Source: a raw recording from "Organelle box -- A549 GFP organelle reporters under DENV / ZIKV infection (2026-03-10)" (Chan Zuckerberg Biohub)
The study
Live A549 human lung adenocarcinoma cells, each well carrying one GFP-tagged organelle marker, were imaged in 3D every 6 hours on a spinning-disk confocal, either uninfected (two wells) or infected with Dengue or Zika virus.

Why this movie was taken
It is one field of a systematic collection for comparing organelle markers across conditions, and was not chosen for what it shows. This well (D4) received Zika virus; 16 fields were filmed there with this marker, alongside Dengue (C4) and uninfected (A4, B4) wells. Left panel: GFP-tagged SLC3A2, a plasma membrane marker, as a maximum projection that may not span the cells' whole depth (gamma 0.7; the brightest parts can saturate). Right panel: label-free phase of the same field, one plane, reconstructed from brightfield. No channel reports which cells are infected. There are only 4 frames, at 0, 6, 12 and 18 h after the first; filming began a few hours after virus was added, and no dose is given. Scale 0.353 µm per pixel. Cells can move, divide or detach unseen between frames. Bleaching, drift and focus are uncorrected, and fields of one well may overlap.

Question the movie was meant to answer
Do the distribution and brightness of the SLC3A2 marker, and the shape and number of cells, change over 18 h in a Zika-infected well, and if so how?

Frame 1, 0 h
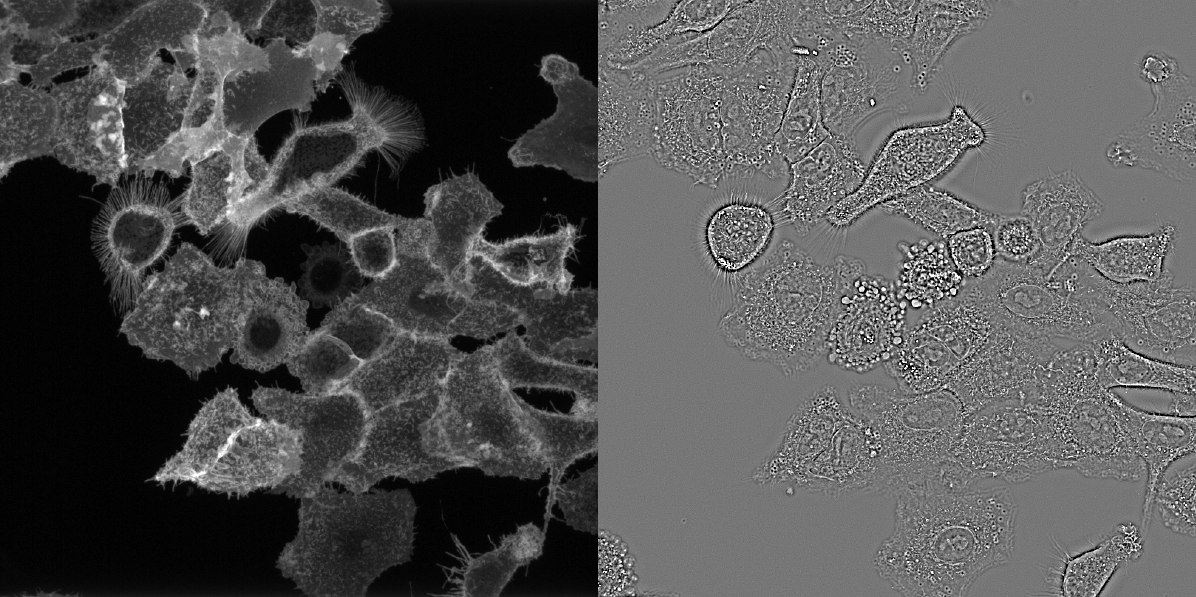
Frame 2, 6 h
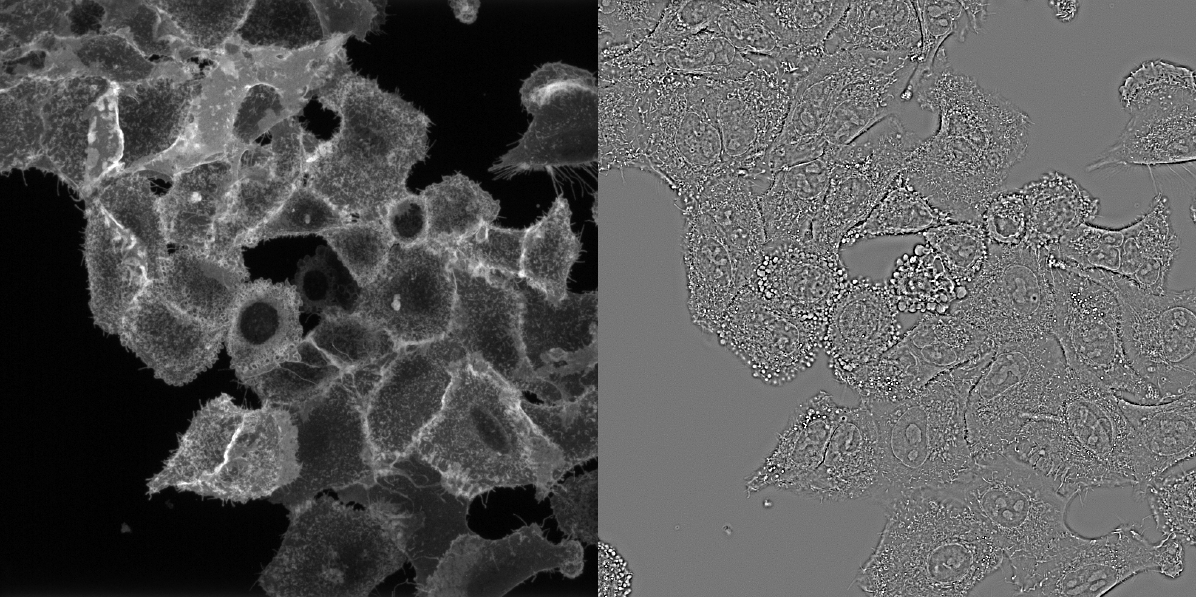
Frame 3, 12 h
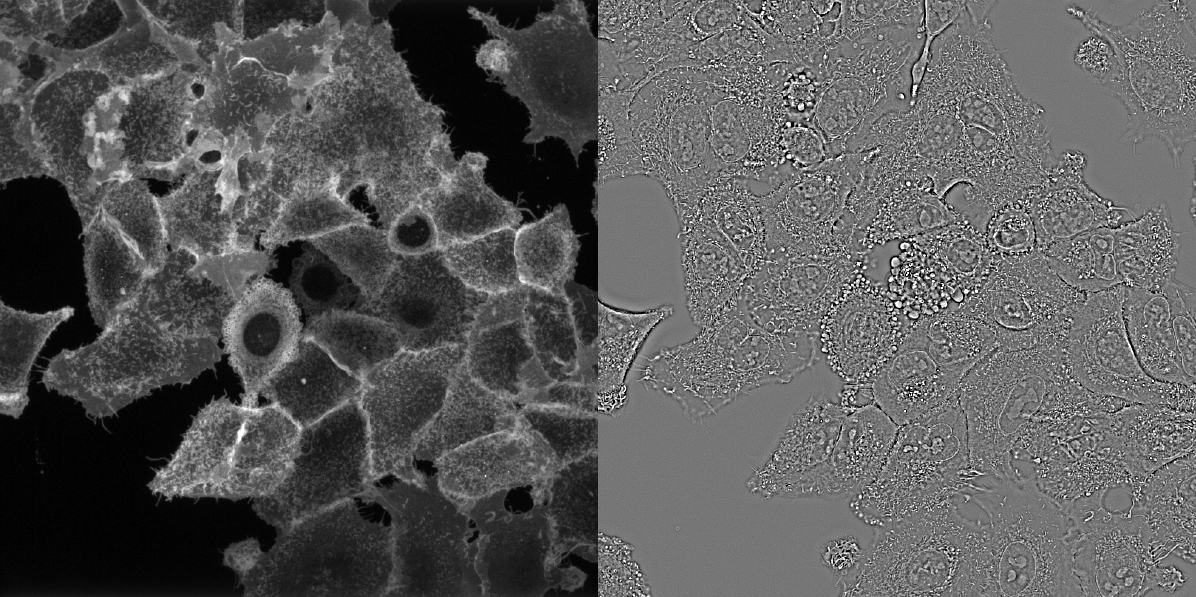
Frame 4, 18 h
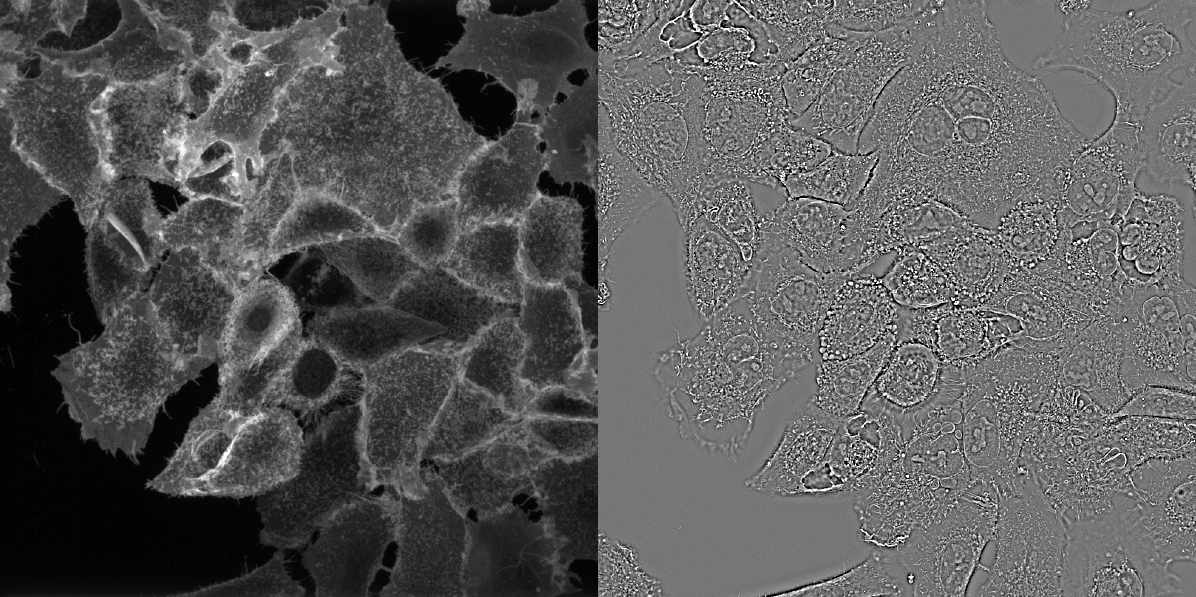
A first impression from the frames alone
Smooth, sharply bordered vacuole-like lobes appear together in scattered cells between 12 and 18 h. In the frames, several non-adjacent cells gain smooth, sharply bounded lobes in phase at 18 h that were absent there at 12 h. SLC3A2 does not trace most of the borders, which argues against plain surface blebs. Zika is known to swell the ER into large vacuoles in other cells. Similar lobes were noted in another field of this well and in a Dengue field, but not in three uninfected fields. Near-simultaneous onset in separated cells would suit a common exposure time. An infection effect is an inference, because no channel marks infected cells and few fields were compared. Swollen endosomes or macropinosomes, thick cell overlaps, or a shift of the phase plane are alternatives.

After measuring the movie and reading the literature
Giant vacuoles appear in Zika and Dengue wells
By 18 hours of filming, cells with large, smooth, fluid-looking bubbles were present in all three fields examined from the Zika-treated and Dengue-treated wells and in none of three fields from untreated wells, which resembles a cell change already described for these viruses, though no marker shows which cells were infected.

First, what could not be tested: no channel marks infection, ER or endosomes, there is no mock inoculum, each virus has one well, and the z-stack is not available. Cause and compartment are therefore inferred.

The bubbles themselves are seen. In the main movie several separated cells that look ordinary at 12 h hold smooth, sharply rimmed compartments at 18 h, up to about 9-14 µm. Nuclei are sharp in the same plane and neighbours lack lobes, so a focus shift is unlikely. The phase panel is a single plane, not a projection, so projection cannot create them; a single plane can hide vacuoles at other heights and can make some overlaps look like lobes. Some smooth bodies are lobed nuclei visible earlier.

The pattern differs between the sampled wells. Shuffled, rotated tiles were scored before unblinding. Among tiles holding cells, 13 of 26 from virus wells and 0 of 26 from uninfected wells had definite vacuoles at 18 h; at 12 h, 1 of 26 and 0 of 24. The fair unit is three fields against three. Five fields had been seen beforehand, so blinding is partial. At 0 and 6 h no field showed packed giant lobes. Cell cover does not explain it: one Dengue and two control fields were nearly equal.

Several results go against a tidy story. One Dengue cell carried perinuclear vesicles from 6 h and lies in one of the 13 tiles; one Zika cell vacuolated by 12 h. Three uninfected tiles were doubtful. The dark-pixel measure was high at 0 h in a control. The claim that SLC3A2 avoids the borders rests on looking: two numeric tests failed their positive controls, and 2 of 8 lobes had a rim above background. SLC3A2 is a projection that may not span the cell, so a faint internal rim could be missed. Swollen endosomes therefore remain a serious rival to ER.

Vacuolation is known in kind. The nearest paper opened is a review describing ER-derived vacuoles in Zika-infected cells; Dengue vacuoles presumed from ER are also reviewed. The primary Zika report could not be opened, and the record has no paper. What is left is a live, label-free example in A549 wells given either virus, and a lead from one cell that appears to lose most of its vacuoles by 18 h.

Next: score all 47 uninfected and virus fields blind cell by cell... with the z-stack, ER and endosome markers and viral antigen.

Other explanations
1. Swollen endosomes or macropinosomes (about 35%). For: a DENV cell at 6 h has two dark vesicles with rims visible by eye in SLC3A2, gone by 12 h; 2 of 8 lobes at later times have a numeric rim. Against: most lobes are larger, angular and packed, with no clear rim by eye. Not settled.
2. Well, medium or inoculum effect without infection of the vacuolated cells (about 20%). For: one well per virus, no mock inoculum described. Against: two virus wells agree, late onset, scattered cells.
3. Cell overlap or gaps between cells (about 5% overall; possible for some lobes in the crowded centre and upper-left island). Against: in ZIKV_8 and DENV_14 lobes lie within single SLC3A2 outlines. The z-stack was not available.
4. Focus or reconstruction artefact (about 3%). Against: sharp nuclei and unaffected neighbours in the same plane.
5. Lobed nuclei or micronuclei: true for a minority of smooth bodies, not for the dark compartments.
6. Surface blebs: blebs in the main movie are bright round beads, unlike these.

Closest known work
Nearest opened: PMC6971992 (passages), a review reporting from time-lapse and electron microscopy that Zika-infected cells form extensive ER-derived vacuoles and die in a paraptosis-like way. Same: large vacuoles in Zika-treated human cells. Differs: infected cells identified there; no A549 in the passages read.
PMC5470047 (Monel et al. 2017), the primary report: tried, not in the open collection; known only through citing papers, which name HeLa cells, fibroblasts and astrocytes.
PMC9555206 (passages): vacuoles in Zika-infected neural progenitors at 9-16 h, more at 72 h, by electron microscopy.
PMC7508361 (passages): vacuolation with ER changes in Zika-infected myoblasts at 48 h.
PMC5342458 (passages): review; Dengue and West Nile vacuoles presumably from ER; transient versus irreversible vacuolation.
PMC9431523 (passages): Zika in A549 at MOI 1; impedance falls from about 24 h with rounding; no vacuole passage returned.
PMC5583673 (no match for 'vacuol' or 'A549'). PMC11581322 (abstract only): transient vacuolation by BK polyomavirus.
Left as new: live, label-free appearance in A549 for both viruses in one experiment, not found in ten searches, and a possible regression in one cell.

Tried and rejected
Automated enclosed-region detector: it mostly marked granules and beads in every field; not used.
Dark-pixel fraction: rose from 12 to 18 h in all three virus fields (0.039 to 0.043, 0.040 to 0.047, 0.022 to 0.044) and fell in the two controls measured (0.036 to 0.025, 0.043 to 0.030). It also reads cell edges, and goes against a simple reading in two ways: ZIKV_4 was higher at 0 h (0.053) than at 18 h, and un2_12 was highest of all at 0 h (0.062). Not evidence for vacuoles.
SLC3A2 rim tests: both failed their positive controls; discarded as evidence for an SLC3A2-free border, and the few positive lobes are reported as contrary hints.
Idea that the ZIKV_8 cell vacuolated at 12 h became the blebbing cell at 18 h: not supported, since the outline appears to stay in place beside it.

